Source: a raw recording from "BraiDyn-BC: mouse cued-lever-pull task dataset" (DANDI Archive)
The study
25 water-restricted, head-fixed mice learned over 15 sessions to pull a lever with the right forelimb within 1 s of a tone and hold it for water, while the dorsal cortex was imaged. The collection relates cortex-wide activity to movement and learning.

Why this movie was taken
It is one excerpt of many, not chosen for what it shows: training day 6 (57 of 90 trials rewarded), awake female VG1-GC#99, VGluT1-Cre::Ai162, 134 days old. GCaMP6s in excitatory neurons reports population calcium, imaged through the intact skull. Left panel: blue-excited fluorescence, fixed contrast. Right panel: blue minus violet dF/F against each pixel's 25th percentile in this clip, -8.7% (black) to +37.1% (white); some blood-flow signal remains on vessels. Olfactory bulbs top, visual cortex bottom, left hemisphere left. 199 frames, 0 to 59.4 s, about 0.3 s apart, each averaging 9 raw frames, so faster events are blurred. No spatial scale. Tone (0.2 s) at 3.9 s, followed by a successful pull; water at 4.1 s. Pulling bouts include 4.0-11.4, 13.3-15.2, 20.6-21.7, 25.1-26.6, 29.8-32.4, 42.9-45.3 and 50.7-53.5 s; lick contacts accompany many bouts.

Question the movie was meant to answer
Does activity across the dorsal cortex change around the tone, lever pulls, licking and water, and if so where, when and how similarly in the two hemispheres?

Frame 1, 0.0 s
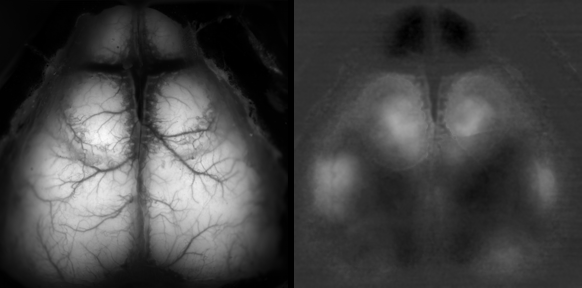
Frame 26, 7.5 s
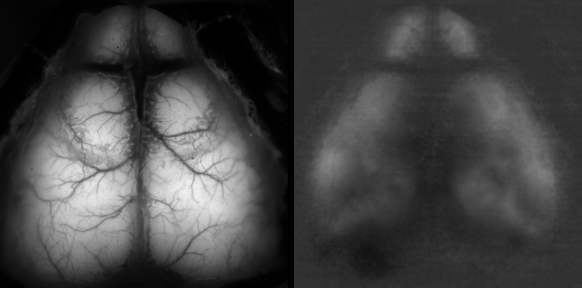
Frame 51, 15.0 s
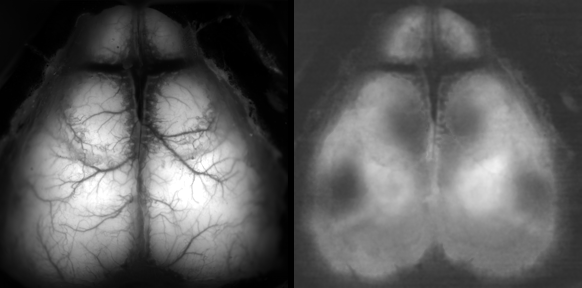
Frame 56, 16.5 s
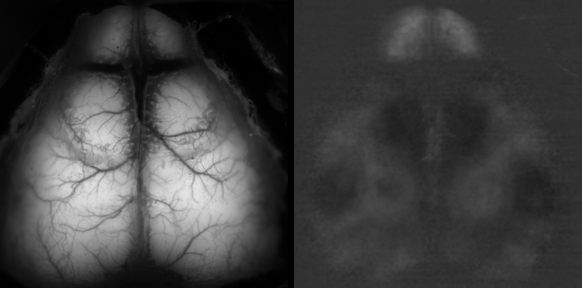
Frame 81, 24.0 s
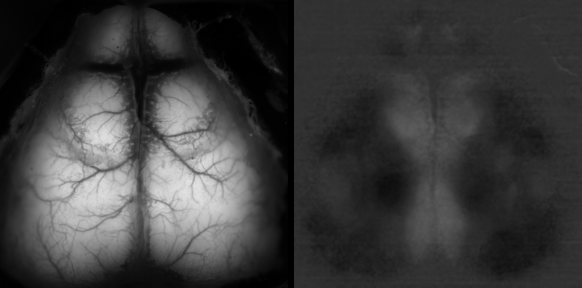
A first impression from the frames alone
Medial frontal and whisker-like patches switch on and off together, opposite to the parietal patches. Seen in frames: at 0.0 s the medial frontal areas and lateral patches are active while medial parietal cortex is low. At 15.0, 44.1, 52.5, 57.6 and 59.4 s roughly the same frontal and lateral territories are dark islands while the parietal patches are bright, almost a negative of 0.0 s. My notes also record medial frontal and lateral cortex rising together at 10.8 and 54.6-55.2 s. Established knowledge: whisker motor and whisker somatosensory cortex are reciprocally connected. Inference: the four islands may be one whisker sensorimotor loop that is disengaged during held pulls, competing with a limb/trunk state. Some medial frontal events I called preparation could then be whisking. A counterexample is the medial frontal rise at 24.9 and 35.1-35.4 s, when lateral cortex was suppressed, although the deepest lateral dip there looks anterior to the whisker-like patch.

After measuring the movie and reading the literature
Frontal and lateral patches pulse together, parietal follows
In this mouse 15 of 17 bursts in a pair of medial frontal spots came with a burst in a pair of lateral spots, and parietal cortex then stayed active longer during held lever pulls, which fits known whisker motor-touch coupling followed by a later parietal response rather than an on/off switch; whisking itself was not measured.

Untested first: no whisker or face motion was available, no atlas was applied, and only 60 s excerpts were seen. Whisking is therefore inferred.

The reader described frontal and lateral islands that switch together and against parietal cortex. The first half holds. Here 15 of 17 frontal peaks have a lateral peak within 0.3 s, against about a third by chance; over five awake movies from four mice it is 77 of 91. Raw correlation is 0.87, and 0.80 remains after removing a global signal or four other regions. The strip just in front of the lateral island is barely linked to the frontal one after global removal (0.23), so simple spread is unlikely. The 10.8 s burst is visible in the uncorrected blue image with parietal cortex flat. Exceptions: the frontal area rises while lateral stays below baseline at 23.7 and 24.9 s, one burst is one-sided laterally, and in rec_16130840 coupling vanishes under global removal, though not under four-region control.

The second half is mostly processing and timing. Raw frontal-parietal correlation is +0.39, and parietal moves oppositely in only 27% of large steps. Global removal alone pushes 44% of cortex below -0.3. What is seen is order: the frontal peak precedes the parietal peak in 9 of 10 long bouts here and 29 of 34 overall. The islands then look dark because their surround stays bright; they remain above rest (+5.1 and +7.1 points), while falling relative to parietal cortex in 10 of 10 bouts. This held-phase contrast is absent in rec_16131080. The 0.3 s averaging and slow GCaMP6s blur any finer lead or lag; averaging cannot create the spatial pairing.

Whisker identity is partly supported. One of two right whisker-pad stimuli in this anaesthetised mouse lit the left lateral and, weakly, frontal markers; the other did not, and evoked lateral peaks lie about 30 pixels behind the island, with slow waves overlapping both. Nose or mouth cortex may contribute. Four of 17 frontal peaks fall outside recorded pulls and licks, compatible with whisking. The coupling persists under anaesthesia, so it cannot diagnose whisking.

The source passages I read do not report this. The coupling is known: motor-barrel correlations near 0.9 raw and 0.7 after global regression, and bilateral barrel-motor maps from barrel neurons. Silencing whisker motor input spares whisking activity in barrel cortex, against a simple loop.

Best reading, about 70%: a known face/whisker motor-sensory pair, then a longer parietal response. Only the held-pull timing may be new, probability 0.1.

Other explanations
1. Licking, jaw or nose cortex rather than whisker, about 30%, overlapping the above. For: 13 of 17 MF peaks here fall in both a pull and a lick episode; LAT lies in front of the evoked whisker peak. Against: 4 of 17 peaks (18.3, 23.7, 37.8, 54.9 s) fall outside all listed pulls and licks, though unrecorded face or tongue movement is possible.
2. General movement/arousal transient with different area time courses, no special pair, about 15%. For: raw correlations are positive everywhere. Against: partial r 0.80 and focal islands at 10.8 and 54.9 s.
3. True mutual suppression of face and limb/trunk networks, about 7%. For: island contrast vs PAR r -0.68 and -0.77, 10 of 10 bouts. Against: islands are above rest in holds, raw correlations positive, and a lag explains the pattern; the contrast may reflect bright surround.
4. Blood flow, motion or processing, <5% for the coupling. Against: rise within one frame, visible in the blue panel with PAR flat. For the 'opposite' part, global removal is the source of the negative sign.

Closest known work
Corrected call numbers. Nearest: PMC5438099 (opened): spontaneous GCaMP6 imaging during head fixation, M1-barrel r about 0.90 without and 0.70 with global regression, V1-barrel 0.07-0.35. Same: frontal-barrel pairing, similar size, weak visual coupling. Differs: no lever task or parietal sequence; seeds there were adjusted to maximise the M1-barrel correlation.
PMC5328594 (opened): barrel neuron spikes map onto barrel and motor cortex of both hemispheres, a consensus network reflecting direct connections. Differs: spike-triggered maps, mostly quiet state.
PMC10860602 (opened): silencing whisker motor input spares whisking activity in barrel cortex; warns against reading co-activation as a causal loop.
PMC11136495 (opened, keyword passages): whisker motion energy correlates with activity in most cortical areas; no island pair in the passages read.
PMC10731520 (opened, keyword passages): whisking and forelimb bouts often coincide and scale with global signal; social touch, not lever pulling.
Left as new: only the held-pull timing, pair decaying while parietal cortex plateaus, which I did not find in these five papers (ten searches).

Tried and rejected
Left-minus-right differences, a test free of shared bilateral signal: MF-LAT 0.65 here but MF-anterior motor 0.66 and MF-anterior lateral 0.57, so not specific; MF-LAT 0.58 and 0.60 in rec_16131137 and rec_16130663; 0.09 and 0.08 (null) in rec_16131080 and rec_16130840. Stimulus-window averages as a whisker map: mixed with slow waves. Difference image titled 37.5 s missed the 37.8 s burst. Earlier held/rest means omitted some brief pulls and had no null; replaced by a check. ROI coordinates were reused across mice without an atlas, checked by eye on seed maps. Single 60 s excerpts, and bouts with licks and pulls cannot be separated.

